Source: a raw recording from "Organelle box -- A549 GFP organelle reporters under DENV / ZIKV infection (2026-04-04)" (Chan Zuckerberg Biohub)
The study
The archive filmed live A549 human lung adenocarcinoma cells in which each well carries one GFP-tagged organelle marker (seven markers in all), either uninfected or infected with Dengue or Zika virus, so that organelles can be compared across conditions over time.

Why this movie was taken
It is one of 9 fields from the Zika virus well D6 of the PEX3 line; Dengue (D5) and uninfected (D4) wells were filmed the same way, one well per condition. It was not chosen for what it shows. Left panel: GFP-tagged PEX3, a peroxisome marker, as a maximum projection that may not span the whole cell depth (spinning-disk confocal, gamma 0.7, fixed contrast; the brightest parts can saturate). Right panel: label-free phase of the same field, one plane. No channel reports which cells are infected. There are 5 frames, at 0, 6, 12, 18 and 24 h after the first; filming began a few hours after virus was added, dose not given. Scale 0.352 µm per pixel. Cells can move, divide or detach unseen between frames; bleaching, drift and focus are uncorrected. Fields of one well may overlap and are not independent replicates.

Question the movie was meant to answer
Do the amount, brightness or distribution of the peroxisome signal, or the shape and number of cells, change over 24 h in the Zika-exposed well, and does any change differ from the uninfected well?

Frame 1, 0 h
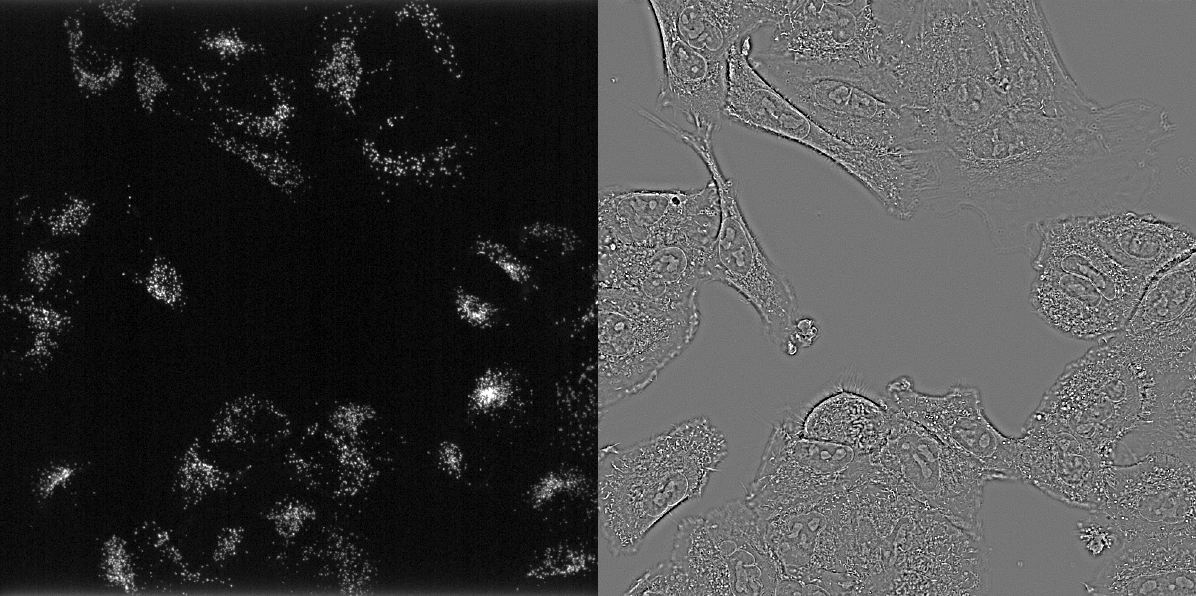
These A549 lung epithelial cells carry GFP on PEX3, a peroxisomal membrane protein that docks PEX19 and its cargo so that new membrane proteins can be inserted. Peroxisomes shorten very-long-chain fatty acids, make ether lipid precursors and handle hydrogen peroxide; they also carry MAVS, an adaptor for antiviral signalling. In earlier studies Zika infection lowered peroxisome numbers, and capsid alone could do so [PMC6678468]; capsid binds PEX19, but a capsid that cannot bind it still depleted peroxisomes in A549 cells [PMC8874546], so the route is open. The next 24 h test whether anything similar appears here.

At this point, a few hours after virus addition, the peroxisome population looks intact: most cells hold many separate PEX3 puncta, scattered or curved around the nucleus, while the broad thin lamella of one spread cell is nearly empty of them. One cell on the right packs its peroxisomes into a dense, partly saturated focus with a sparser halo, probably by dynein transport toward the centrosome. Brightness and spread already differ between neighbours, so single-cell differences cannot be read as infection.

The cells are mostly flat and attached in islands, with clear nuclei and nucleoli. One domed cell in the lower island has drawn back its free edge, leaving fine retraction fibres, and holds a patch of short rods that its peroxisomes avoid; these are probably condensing chromosomes, so it may be entering division. A few blebbed clusters suggest limited death. Without an infection marker, this is a starting point, not an uninfected baseline.

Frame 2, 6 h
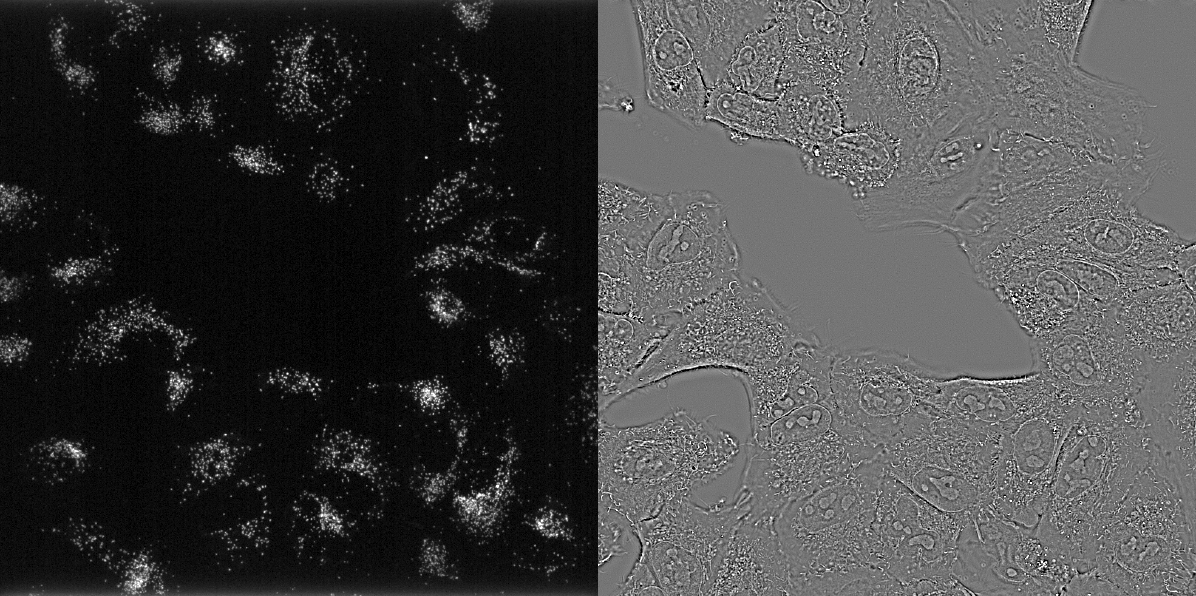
Over these six hours the A549 cells spread and migrated into open space, raising the cell-covered area from about two thirds to four fifths. The lower island, which already touched the right island by a narrow bridge, has filled the bay beneath that bridge and now also meets the left island, and the upper and right islands share a broad front. A spindle-shaped cell whose thin processes reached from the left island toward the upper one is no longer recognisable there, so those two islands have separated. This spreading takes active actin-driven lamellae and adhesion, and the cells remain flat with clear nuclei and nucleoli, without obvious vacuolation or widespread rounding. The domed cell in the lower island is no longer evident; two nuclei now sit pressed together near its place, which would fit division, but the interval hides whether it divided or simply flattened.

The peroxisome population shows no obvious loss: PEX3 still marks many separate puncta in most cells. What changes is their arrangement, with arcs cupping nuclei and, in the right-hand island, a thin band that probably follows microtubules through a stretched cell. The extreme dense focus is gone; a looser cluster nearby may be the same cell with its peroxisomes dispersed, though identity is uncertain. Spreading and cell movement explain this rearrangement without invoking Zika, and an early infection could still be silent here.

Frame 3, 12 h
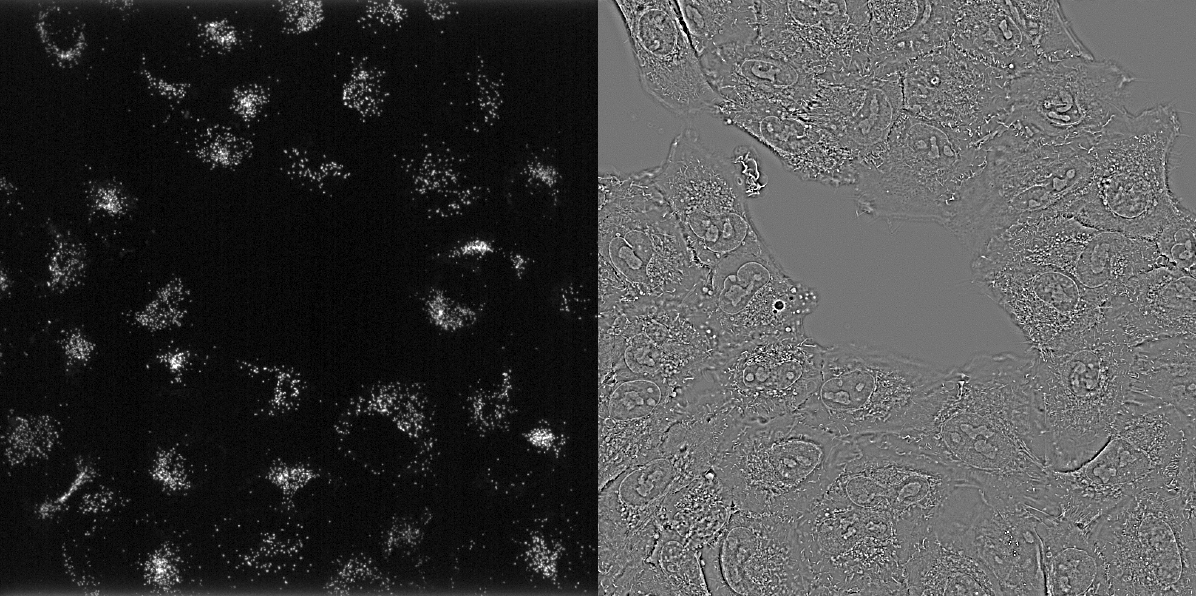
The A549 cells keep closing their sheet: the small opening between the left and lower islands is now covered, and the left-hand cells have pushed into the central gap, which remains open. Most cells stay flat and adherent with clear nucleoli, so there is no widespread cytopathic effect. A shrivelled fragment in the gap could be a cell that died nearby or debris. A few cells, including one at the gap edge, contain round vacuole- or droplet-like bodies; too few to assign to virus rather than stress or ordinary endolysosomal or lipid turnover.

Peroxisomes remain abundant as separate PEX3 puncta, but several cells now gather them beside the nucleus. In the lower island they ring one nucleus thickly on one side; in the right-hand island one cell packs them into a short bar. Dynein-driven transport or crowding probably explains this. Zika is known to reorganise perinuclear ER and cytoskeleton in other cells, but similar clusters existed at 0 h, so this is not an infection signature.

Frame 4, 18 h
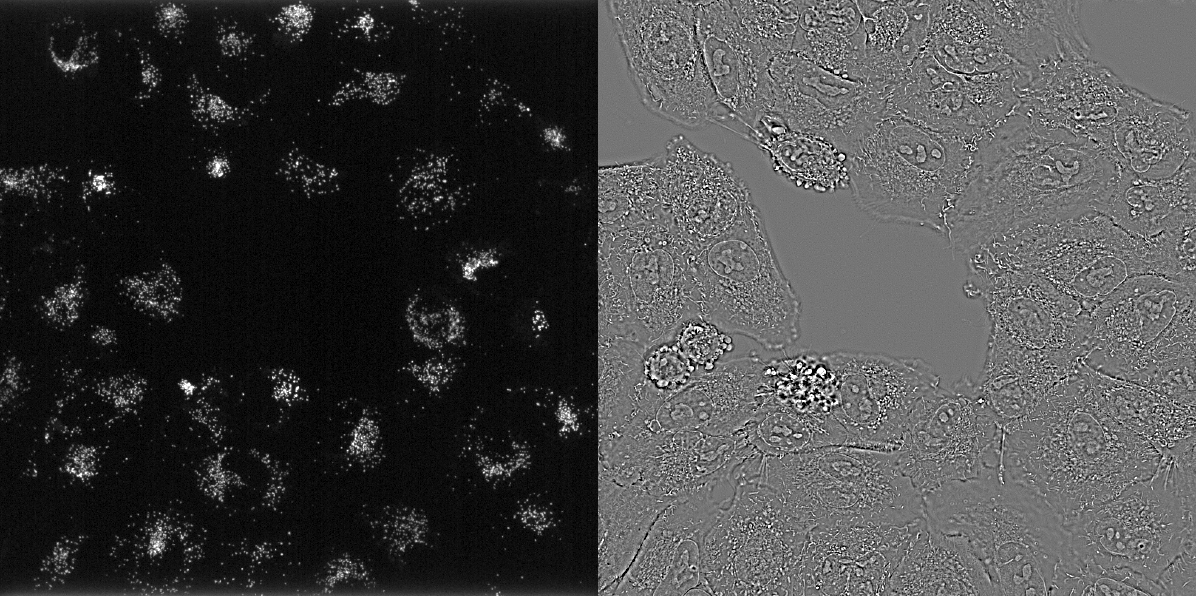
A small subset of cells has now rounded up and blebbed. One at the upper-island edge is contracted, with blebs along its margin but a visible nucleus; two small, similar round cells touch each other beside the left island; and at the lower margin of the gap a heap of coarse round bodies, with no nucleus to be made out, lies among flat cells. At 12 h there was only one shrivelled fragment. The heap fits apoptosis-like fragmentation best. The contracted cell may only be stressed, and the pair could be daughters of a recent division, since cells often bleb as they respread. In earlier work Zika began to round A549 cells about a day after infection [PMC9431523], so an early viral effect is possible, but detachment stress or background turnover could do the same. Most cells stay flat with clear nucleoli, and the gap stays open.

Peroxisomes remain abundant across the sheet. The contracted upper cell and the heap each contain a compact, bright PEX3 focus, probably peroxisomes crowded together as cytoplasm shrinks. A still-attached cell at the top of the left island packs its peroxisomes just as tightly, so compaction is not confined to rounded cells. One of the pair shows almost no puncta, though a tall cell may rise out of the imaged depth. A few attached cells, including one beside the heap, show fewer, coarser, brighter puncta, perhaps from clustering or enlargement. These are local rearrangements, not field-wide peroxisome loss, and which cells are infected is not reported.

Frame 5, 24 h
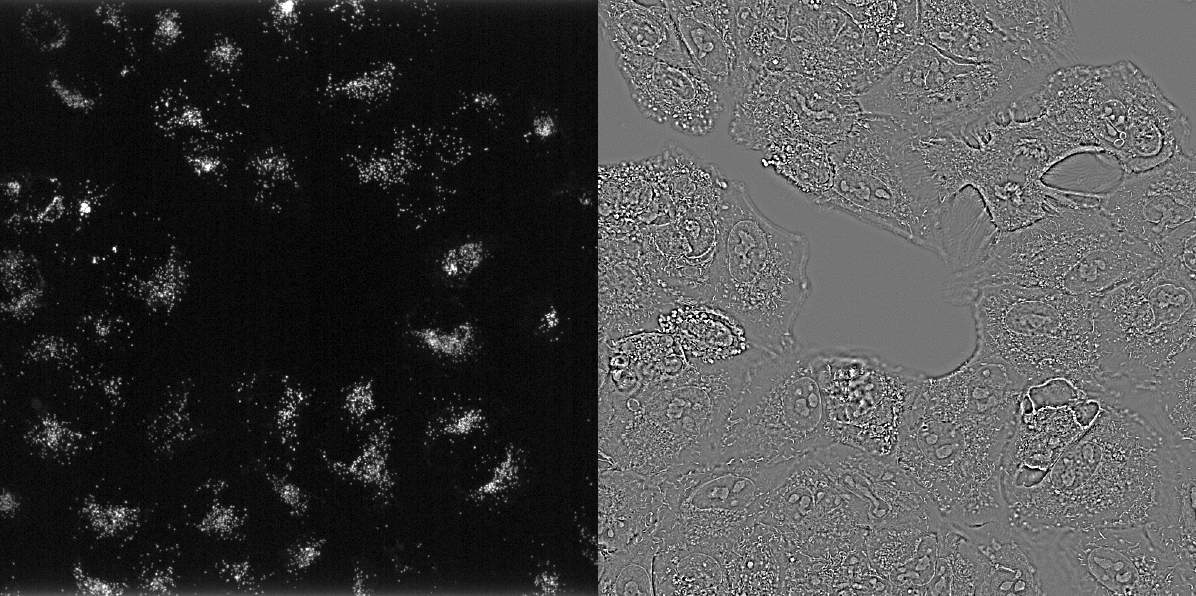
One cell in the upper-right sheet is dividing. It holds two parallel, comb-edged chromosome masses about 16 µm apart with no nuclear outline, as in late anaphase, where a cell with a single large nucleus lay at 18 h. As it divides, its margins have drawn away from neighbours, leaving openings crossed by fine retraction fibres that still tether it to the substrate. Its peroxisomes stay as separate PEX3 puncta scattered through both halves, so each daughter should inherit a share. At least part of this population is therefore still cycling.

Some rounded cells have probably spread again. A cell at the upper-island edge lies flatter, with separate puncta around a looser cluster, and the pair beside the left island has broadened, one still blebbed but with a clear nucleus. If these are the same cells, recovery or respreading after division fits. The heap of coarse bodies at the lower gap margin is no longer distinct; a cell near there is filled with round bodies over one side, with coarse puncta on the other. It may be vacuolated, or may overlie or have engulfed the remains.

Stress still affects a minority. Cells at the top of the left island have become thick and granular, their PEX3 collapsed into a tight focus, a bright rim and isolated spots; one of the pair holds a few large round bodies; and a lower-right cell has shrunk, leaving smooth hollows around it while keeping many puncta. Zika can cause vacuolation, but crowding could contribute.

Peroxisomes remain abundant and unevenly clustered, without obvious field-wide loss over 24 h.

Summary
PEX3 sits in the peroxisomal membrane and helps bring in new membrane proteins, so its puncta report where peroxisomes lie and roughly how many there are, not how well they work. Peroxisomes move along microtubules in mammalian cells [PMC5888202], so cell spreading and crowding can redistribute them.

At 0 h the A549 cells formed islands, most with many dispersed puncta; one domed cell was probably entering division. By 6 h the islands had spread and largely joined. By 12 h the small left opening had closed, and some cells gathered peroxisomes beside the nucleus. At 18 h a few cells were rounded and blebbed, one heap of coarse bodies looked apoptotic, tight PEX3 foci appeared in both rounded and attached cells, and a few attached cells held fewer, coarser puncta. By 24 h some rounded cells had apparently flattened again, one cell was in late anaphase with its margins drawn back on retraction fibres, left-island cells were granular with collapsed PEX3 foci, and one cell looked shrunken. The central gap had narrowed but stayed open. Most cells remained flat and peroxisome-rich throughout.

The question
The movie answers this partly. There is no field-wide loss: detected puncta rose about a tenth over 24 h. Cell-covered area rose more, from about 68 to 89%, and nuclei from roughly 28 to the mid-40s by eye, so puncta per covered area fell about 17%. Division contributed, but entry from outside the field cannot be separated. Distribution changes cell by cell: dense juxtanuclear clusters occur at every stage, including 0 h, while coarse, sparse puncta are clearest at 18 and 24 h. Rounding and vacuole-like bodies affect a minority.

Against the uninfected well there is a hint, not proof. Puncta per covered area changed by about -17, -3 and -25% in three Zika fields including this one, and by +1, +27 and +20% in three uninfected fields, where total puncta about doubled as cells filled the space. Denser packing in the control, merging of clustered puncta, and one well per condition could each explain this. Dense PEX3 clusters, contracted or blebbed cells and mitotic rounding also occur without virus; heaps of coarse fragments were seen in all three Zika fields and not clearly in the uninfected ones. Infected cells are unmarked.

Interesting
1. A flat cell in the right-hand sheet holds only some 10 to 16 coarse, bright puncta at 18 and 24 h, if it is one cell. Its peroxisomes may be enlarged, clustered or partly lost. The pattern is clear; its cause and link to Zika are not. Super-resolution imaging of PEX3 and catalase, with viral envelope or NS3 staining, would test this.

2. In the right-hand island, a compact PEX3 bar beside a nucleus at 12 h is bent at 18 h and loosens into an oval cluster by 24 h, probably in one cell. Dynein-driven gathering, or exclusion by reorganised ER, could explain it. My confidence is moderate for persistence beside the nucleus, low for mechanism. Frequent imaging with microtubule and ER markers, dynein inhibition and viral staining would help.

3. Some rounded cells at 18 h apparently flatten by 24 h, while a neighbouring heap of fragments looks like true death. Reversible blebbing, respreading after division and apoptosis may be mixed here; my confidence is low because identity is lost between frames. Imaging every 10 minutes with caspase, nuclear and lysosomal dyes, in all three wells, would separate them.

